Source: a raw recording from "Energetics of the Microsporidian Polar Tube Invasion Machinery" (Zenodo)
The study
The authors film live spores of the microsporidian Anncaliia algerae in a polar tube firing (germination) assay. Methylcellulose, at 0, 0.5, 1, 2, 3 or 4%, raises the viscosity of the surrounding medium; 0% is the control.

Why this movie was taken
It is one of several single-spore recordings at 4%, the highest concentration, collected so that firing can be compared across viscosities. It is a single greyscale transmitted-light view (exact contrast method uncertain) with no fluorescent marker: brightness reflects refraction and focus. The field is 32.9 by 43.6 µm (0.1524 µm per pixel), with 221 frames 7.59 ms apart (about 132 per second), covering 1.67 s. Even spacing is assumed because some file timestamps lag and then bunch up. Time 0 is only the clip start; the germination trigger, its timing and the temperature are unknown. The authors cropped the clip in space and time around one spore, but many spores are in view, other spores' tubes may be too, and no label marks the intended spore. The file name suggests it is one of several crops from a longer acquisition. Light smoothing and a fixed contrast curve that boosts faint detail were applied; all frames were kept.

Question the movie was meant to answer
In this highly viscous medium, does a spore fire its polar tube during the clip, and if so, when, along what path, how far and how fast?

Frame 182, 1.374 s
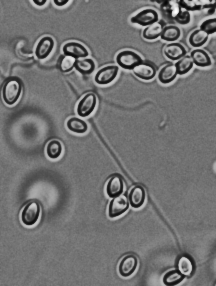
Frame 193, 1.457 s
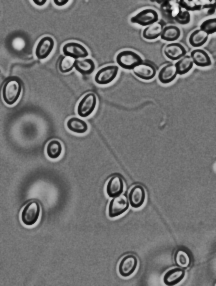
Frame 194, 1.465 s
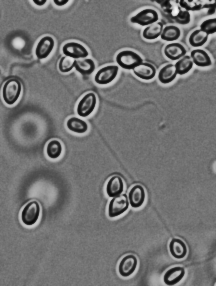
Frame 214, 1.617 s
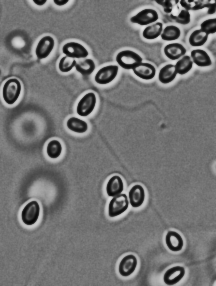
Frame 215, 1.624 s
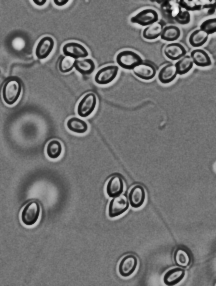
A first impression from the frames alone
Rapid droplet filling coincides with thinning of the whole tube: the tube itself may store and squeeze out the cargo. Seen: the tube tip swells from about 1.1 to 1.7 µm by 1.427 s and levels off near 1.9 µm by about 1.44 s. The full 40 µm tube turns thin and faint between 1.427 and 1.442 s. Inference: a 1.9 µm sphere holds about 3.6 µm³, and a 40 µm cylinder would hold that volume at a mean inner diameter of only about 0.34 µm. Much of the sporoplasm could therefore already be stretched along the tube during the pause. Collapse of a distended elastic wall could drive the last expulsion, instead of pressure reaching all the way from the spore. Near-simultaneous thinning along the length favours a stretched reservoir over a compact plug travelling from spore to tip. The identity of the droplet is not proven.

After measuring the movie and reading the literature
Polar tube thins as its droplet fills
In all three recordings that show this parasite releasing a clear droplet from its injection tube, the tube becomes much fainter and thinner-looking within a few hundredths of a second, mostly after the droplet has begun to grow; whether the tube's own recoil pushes the cargo out was not tested.

What is not tested comes first: nothing labels the cargo, tube volume was not measured, and no force was measured. Whether tube recoil pushes the cargo out remains open.

A microsporidian spore fires a hollow tube, pauses, then delivers its contents at the far end. In this movie the tube is a thick line during the pause. A round body, probably the sporoplasm, then swells at the hooked tip while the tube fades to a fine thread.

The fading is real. Contrast falls by roughly half or more along the proximal, mid and distal stretches in frames 184-193. One older tube is unchanged and another dims by about a tenth. The steep part takes about 30-45 ms. The droplet reaches about 1.6 µm, or 2.1-2.3 µm³, less than the first reader's 3.6. Late frames are misordered, but frames 182-193 are not.

Thinning accompanies a compact droplet in 3 of 3 events: this movie, another in 4% methylcellulose and one without any. Of three other movies with tubes that stay thick, two lack a clear droplet; the third has a blurred tip body and may be a counter-example.

In all 3 events the droplet starts growing before the steep thinning. In the main movie about 40% of its final volume is out while mid-tube contrast is still full, though small droplet sizes are uncertain. The order is not perfectly clean. Proximal contrast has dropped about 15% and distal contrast about a fifth of its fall by then, and in the 0% movie a small distal fall coincides with the droplet's appearance. The simplest reading is that the spore still feeds the tube early on. The firing spore's outline shrinks about 15% in the 0% movie, but not in the main movie, where focus changes. That support is 1 of 2. Both measured spores move toward their tubes, as recoil would produce.

A travelling plug is neither shown nor excluded. One 4% movie has no resolvable front; the 0% movie has a distal delay that rests on three points; the main movie is mixed.

The source paper attributes final delivery to wall buckling or bubbles; I found no tube thinning in the passages read. The nearest paper, on Vairimorpha necatrix, shows wide full tubes and narrow empty ones and proposes stretch and contraction. A review calls the tube elastic. What is left as new is the live timing in three A. algerae events. This is a new case of a known kind.

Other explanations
1. Tube is the main store and its elastic collapse is the main drive (first reader), about 20%. For: no resolvable front in 4% spore 8 (slope 0.033 +/- 0.041 frames/µm); stretchable wall proposed in print. Against: in the main movie about 40% of the droplet volume is out before mid-tube B thins; a 45 µm tube at 190 nm (maximum in another species) holds only 1.3 µm³, while 2.1-2.3 needs about 0.25 µm (arithmetic). A review gives up to 600 nm, so volume does not exclude it. A passive tube and a driving tube look the same here.

2. Plug or cargo tail passing from spore to tip, tube relaxing behind it. For: 0% spore 8 fit gives 0.099 +/- 0.018 frames/µm, about 1,300 µm/s; main segment B has that order. Against: no bulge seen; no front in 4% spore 8; main movie not monotonic; the 0% slope rests on the three distal points, since half-times within the proximal piece show no steady order (188.8, 190.3, 190.0, 189.8, 190.2, 189.6), and that tube also moves sideways. Not excluded at 7.59 ms; it may be the same event as the best explanation.

3. Spore-wall buckling or bubbles push the cargo (source paper). Compatible; shrinkage seen in 1 of 2 spores measured, buckling not resolved.

4. Focus, sideways motion or straightening. Cannot explain all of it given the older tubes, but may contribute. About 5%.

5. Misordered frames. Real after frame 193, not in 182-193.

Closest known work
Nearest: PMC10931468 (opened, passages), Vairimorpha necatrix cryo-tomography. Same: cargo-filled tubes wide (>120 nm, to 190 nm) and thin-walled, empty ones narrower and thick-walled; proposes the wall stretches as cargo passes and contracts once sporoplasm is ejected. Differs: another species, static snapshots. Left as new: the live order and duration of thinning against droplet growth, in 3 A. algerae events.

PMC10468886 (opened, passages): review saying the tube is elastic, enlarges to 600 nm for cargo and shortens after release; cites Takvorian 2020 on A. algerae (not opened). No live kinetics in the passages read.

PMC7526891 (opened): A. algerae live imaging with static phase, nuclear pause, cargo emergence and 3% shortening; raises tube flexibility as a hypothesis. No thinning found in the passages read.

PMC10942582 (opened): see source-paper field. PMC10865828 (abstract only, not opened): sporoplasm membrane formation.

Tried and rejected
Global focus change as the sole cause. Single clean front in the main movie (not monotonic). The old-tube control for 4% spore 8 in a check seemed to fade from 18.9 to 13.8; its background window overlapped the firing tube, and the narrower side-by-side measure in a check still shows that tube dipping from 29 to 25-28. The fixed-window droplet signal for 0% spore 8 misses the early droplet, so the image panels were used. Main-movie spore area is confounded by focus. Contrast could not be converted to volume without refractive indices.

Could the data handling have produced it? Smoothing and the contrast curve are fixed, so they cannot create a change in time, but the curve distorts fractional falls and droplet sizes. One focal plane means out-of-plane motion may contribute. The authors' crops select firing spores, so no frequency is claimed.

